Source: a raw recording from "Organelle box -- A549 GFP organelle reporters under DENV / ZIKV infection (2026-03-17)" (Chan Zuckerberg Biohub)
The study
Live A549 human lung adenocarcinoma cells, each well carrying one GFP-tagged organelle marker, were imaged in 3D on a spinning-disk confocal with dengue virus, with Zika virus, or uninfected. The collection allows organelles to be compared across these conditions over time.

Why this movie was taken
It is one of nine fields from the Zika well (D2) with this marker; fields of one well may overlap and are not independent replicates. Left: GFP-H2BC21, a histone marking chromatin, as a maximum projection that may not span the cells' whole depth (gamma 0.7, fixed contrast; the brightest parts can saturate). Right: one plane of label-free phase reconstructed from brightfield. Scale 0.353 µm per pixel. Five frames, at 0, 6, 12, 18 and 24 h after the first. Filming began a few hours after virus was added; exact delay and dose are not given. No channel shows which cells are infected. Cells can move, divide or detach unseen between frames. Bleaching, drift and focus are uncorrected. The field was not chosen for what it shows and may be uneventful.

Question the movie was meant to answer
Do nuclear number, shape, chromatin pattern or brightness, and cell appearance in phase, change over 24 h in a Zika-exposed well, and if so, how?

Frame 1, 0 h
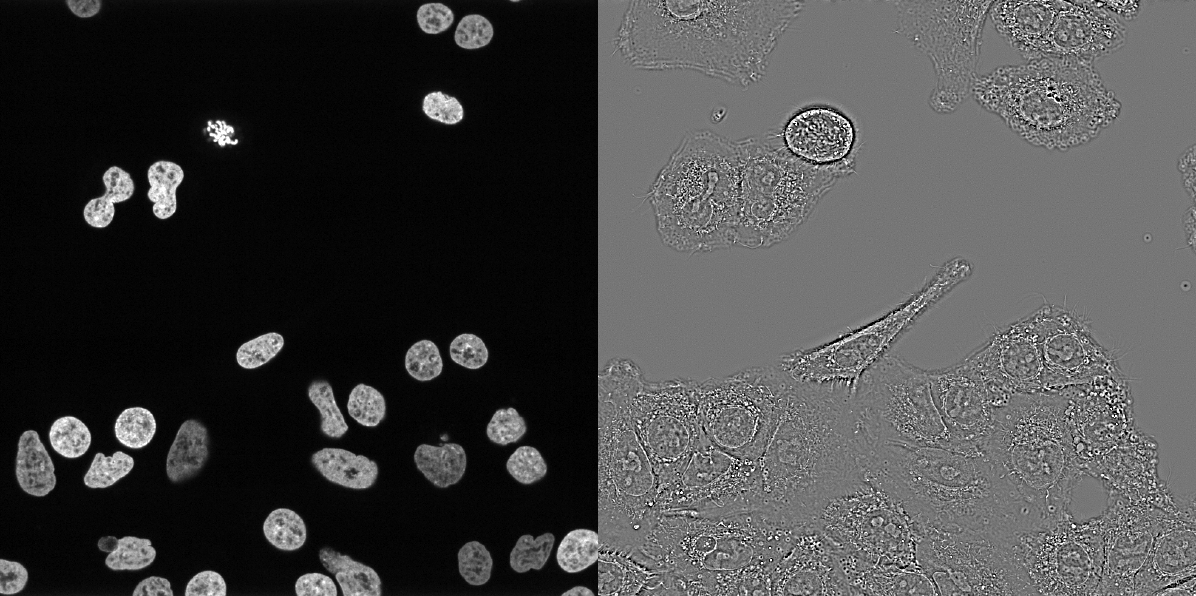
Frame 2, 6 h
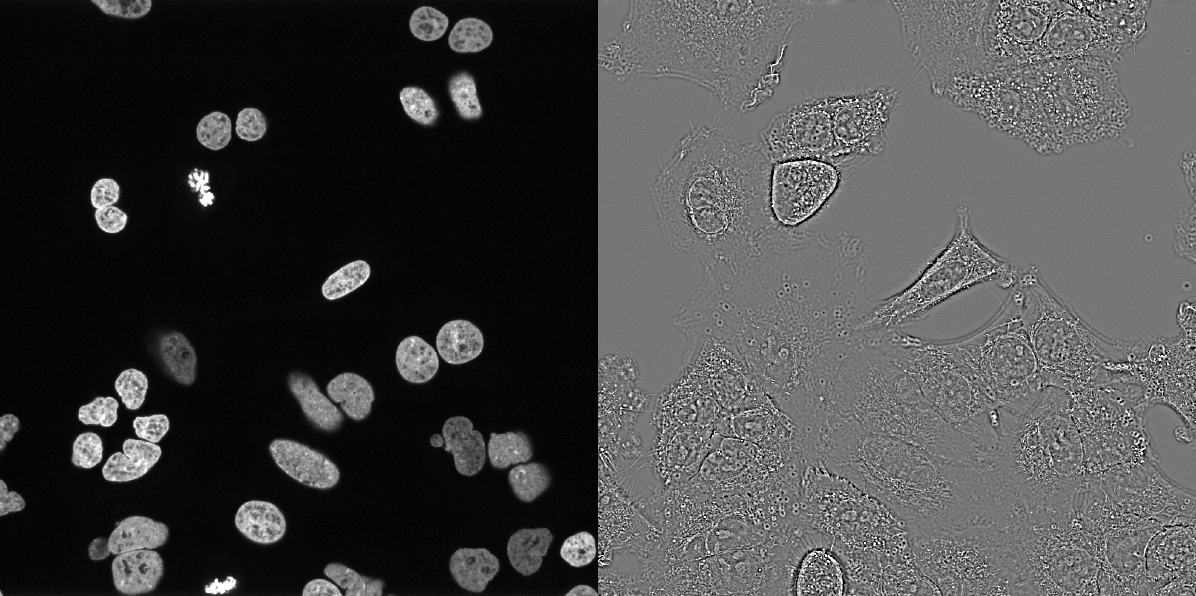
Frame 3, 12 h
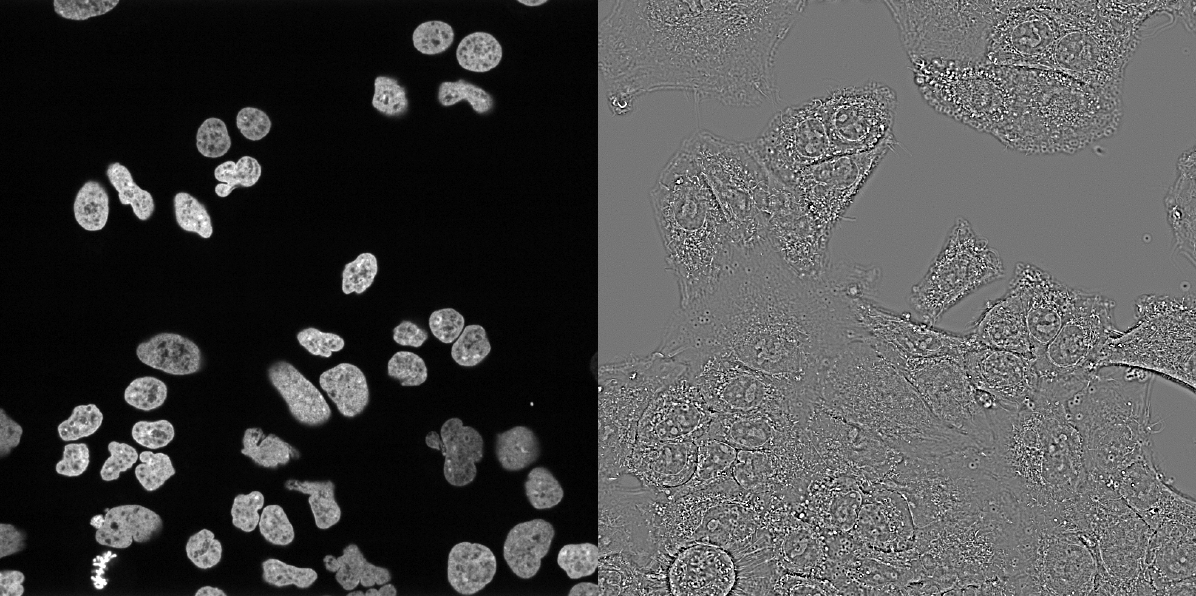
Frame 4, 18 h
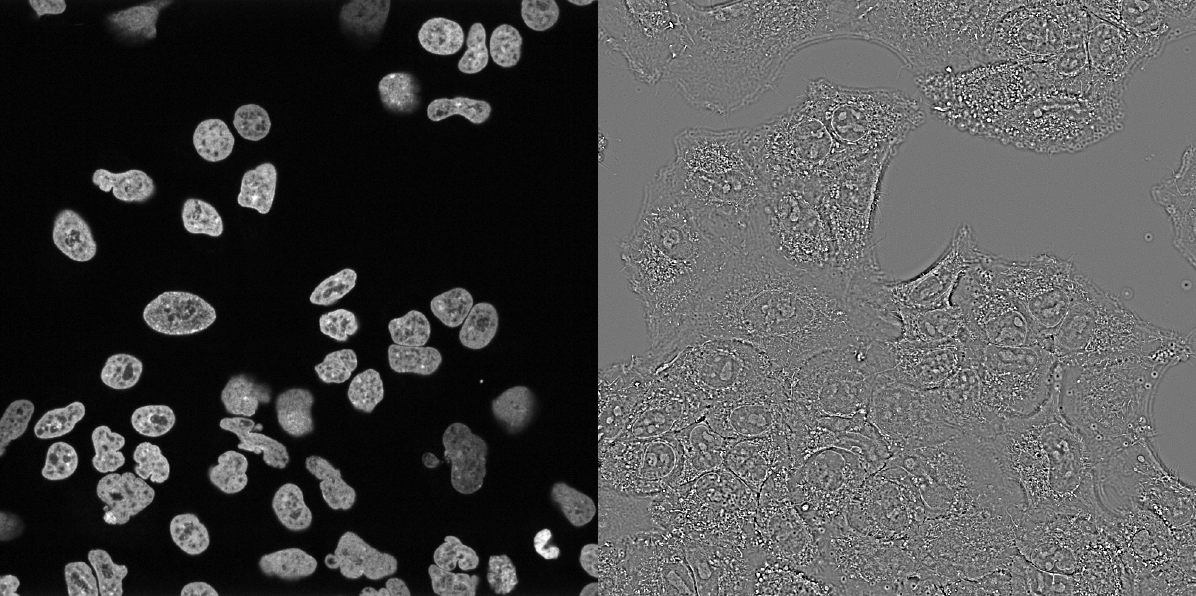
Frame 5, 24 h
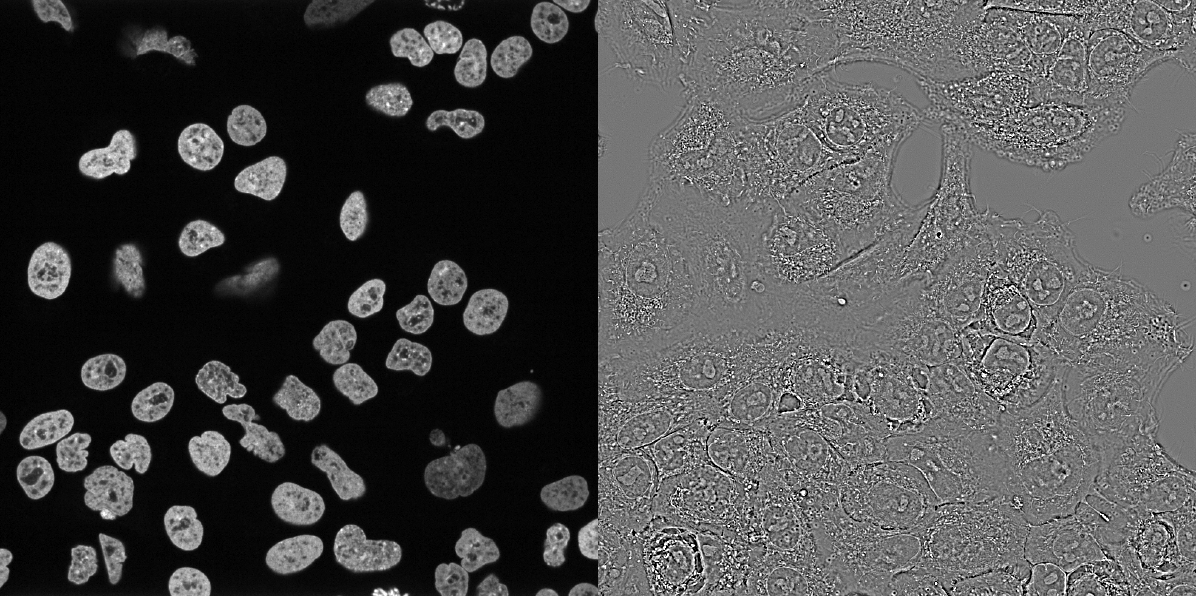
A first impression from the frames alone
Cells with perinuclear vesicle-like rings may also carry coarser, more angular nuclei. Seen: at 24 h, several cells with dark perinuclear rims and coarse vesicle-like structures seem to overlie nuclei with mesh-like chromatin and knobbly or angular outlines. The clearest is a central-island nucleus with small edge protrusions and an angular neighbour. Nuclei outside these cells are mostly smoother. Known: Zika remodels perinuclear ER, and cytoplasmic vacuolation has been reported in infected cells. Inference: swollen membranes could press on the nucleus, or shared stress could change both compartments. The notes treat the cytoplasmic change and nuclear shape separately; a match within the same cells would be a stronger sign than either alone. Recent mitosis and crowding are strong alternatives.

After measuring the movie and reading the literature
Late cell rings seen; nuclear match unproven
By 24 hours six cells in one field of a Zika-exposed well had coarse granular rings around the nucleus, but their nuclei could not be shown to be coarser or more angular than those of other cells once focus, brightness and size were allowed for.

The nuclear half of this finding failed the test it most needed, and the infection half could not be tested: there is no viral or ER marker.

Zika virus rebuilds the endoplasmic reticulum beside the nucleus, so a cell with an altered perinuclear zone might have an altered nucleus too. The first reader proposed that ringed cells carry coarser, more angular nuclei.

The rings are there. At 24 h, 6 of 49 segmented nuclei in this field are surrounded by coarse, dark-edged granular bodies. A roughness score of the adjacent cytoplasm passes a fixed level in 2, 2, 2, 1 and 9 cells over the five frames, so this is a 24 h event, not an 18 h one. Four of the six link to ring-free interphase nuclei at 18 h. For the other two, recent division remains possible. Among shuffled phase crops I picked seven strong rings, six here and one in Zika field 7, none in Zika field 1, two uninfected fields or one dengue field. I could recognise the main-movie cells, and weaker rings were not Zika-specific.

The nuclei are less clear. Raw texture is higher in the six, not significantly (AUC 0.72, p=0.07), and one of the two named central nuclei is among the smoothest. Texture rose by 27 to 86 % in four of four tracked ring cells, but edge sharpness rose by 30 to 124 %, and the two go together in all tracked nuclei (rho 0.71). With sharpness, brightness and area taken out, no effect is left (AUC 0.55, p=0.67). The measure does find prophase chromatin. The adjustment may remove some real coarsening, and six cells give little power, so this is not proof of absence. A maximum projection of limited depth could have produced the change: the two central nuclei are blurred at 18 h and sharp at 24 h.

Outline leans the expected way: six of six ring nuclei are less convex than the median, adjusted p=0.05, or 0.08 within the field. But the clearest ring cell elsewhere has a smooth round nucleus, lobed nuclei are common without virus, and concavities face rough cytoplasm no more in Zika than in uninfected fields (p=0.64).

Stained Zika-infected cells with a perinuclear viroplasm and a bean-shaped nucleus at 24 h are already printed (PMC8699624). Only a texture change would be new. The record reports nothing on this.

My reading is a late cytoplasmic change in a few cells of one field, of untested cause, with a nuclear texture match that focus may explain. Stacks, all nine fields and an antigen stain would decide the outline trend.

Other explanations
1. Zika replication compartment or swollen ER pressing on the nucleus, about 20 %. For: late onset, 7 of 7 strong rings in Zika fields, adjusted outline trends (p=0.05-0.06), concavity facing rougher cytoplasm in five of six ring cells and in this field overall (median log ratio 0.175, p=0.006), printed bean-shaped nuclei. Against: flat adjusted texture; concavities face rough cytoplasm in uninfected field 6 too (0.086, p=0.03; 0.18, p=0.009 for larger concavities); Zika v uninfected p=0.64.
2. Shared stress or early death, about 10 %. For: ring nuclei are dimmer in this field (p=0.04 in a check, but p=0.10); field 7 has a vacuolated cell with a broken-up nucleus. Against: the seventh strong ring cell has a smooth round nucleus (solidity 0.98).
3. Recent mitosis, about 10 % for the set. Against for four of six, which link to interphase nuclei at 18 h. Live for two of six: near 556,544 a bright compact nucleus stood at 18 h, and the link shows area +52 % and brightness -45 % by 24 h; near 82,564 a mitosis at 12 h is followed by paired nuclei at 18 h.
4. Crowding and ordinary A549 variation: strong for shape. Median 24 h solidity is 0.958-0.967 in all six movies and lobed nuclei occur in uninfected and dengue fields.
5. Focus: strong for texture; does not easily explain the coarse bodies in phase.

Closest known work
NEAREST, PMC8699624 (opened at passages): Zika-infected cells at 24 h gather ER into a toroidal viroplasm beside the nucleus, and the nucleus is typically distorted into a concave bean shape next to it; dengue 2 forms similar viroplasms. Same: perinuclear change and nuclear deformation in one cell, similar timescale. Differs: fixed, antigen-stained SNB19 cells; no chromatin-texture score in the passages read. Left as new: only a chromatin-texture change in ring cells, which these data do not support.
PMC10754076 (opened at passages): live imaging of Zika ER clusters converging into perinuclear compartments. Differs: ER reporter; no nuclear shape or chromatin in passages read.
PMC13288479 (opened at passages): Zika and West Nile replication vesicles cluster on one side of the nucleus in A549. Differs: immunostaining; no nuclear measurement in passages read.
PMC9555206 (opened at passages): Zika-induced vacuoles in neural progenitors, citing Monel 2017 for massive vacuolation. Monel itself (PMC5470047) could not be opened.
PMC9431523 (opened at passages): Zika cytopathic effect in A549 by impedance; no nuclear texture.
PMC7354628 (abstract only): Zika and dengue alter nuclear pore proteins; not chromatin pattern.

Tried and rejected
Continuous ring score v texture at 24 h: main movie rho 0.38 (p=0.01), partial 0.12 (p=0.44); Zika 1 0.36 (p=0.01), partial 0.25 (p=0.08); Zika 7 partial 0.10; uninfected and dengue partial about -0.09.
Ring v solidity, partial: main -0.32 (p=0.03), Zika 7 -0.25 (p=0.06), Zika 1 -0.21 (p=0.13); uninfected -0.23 and 0.01, dengue 0.21. Suggestive, not separable: one uninfected field matches.
The ring score is not specific: it flags rounded, granular and edge cells. Dengue has 7 of 35 above threshold at 24 h and 9 of 23 at 0 h; uninfected 1 of 36 and 3 of 48 at 24 h.
Zika 1: five high-score cells have coarser raw texture (0.229 v 0.194, p=0.009) and much dimmer nuclei (0.185 v 0.408); this favours the claim but could be dim clones, focus or noise at low signal.
Zika 7: six high-score cells have lower solidity (0.905 v 0.965, p=0.02), no texture difference (p=0.93); the group includes the vacuolated cell with a broken-up nucleus.
One Zika 7 nucleus with a ring rise of 20 units gained only 1 % texture (adjusted 6th percentile); the vacuolated cell and two others rank 94th-99th adjusted.
The sixth ring cell (556,544) linked with texture -4 %, a doubtful link; 82,564 was not linked. The seventh strong ring (Zika 7) was not matched in the pooled nuclear test.
Uninfected field 4 is black at 6 h and unusable at 12 h. Touching nuclei may be merged or split; no manual correction.

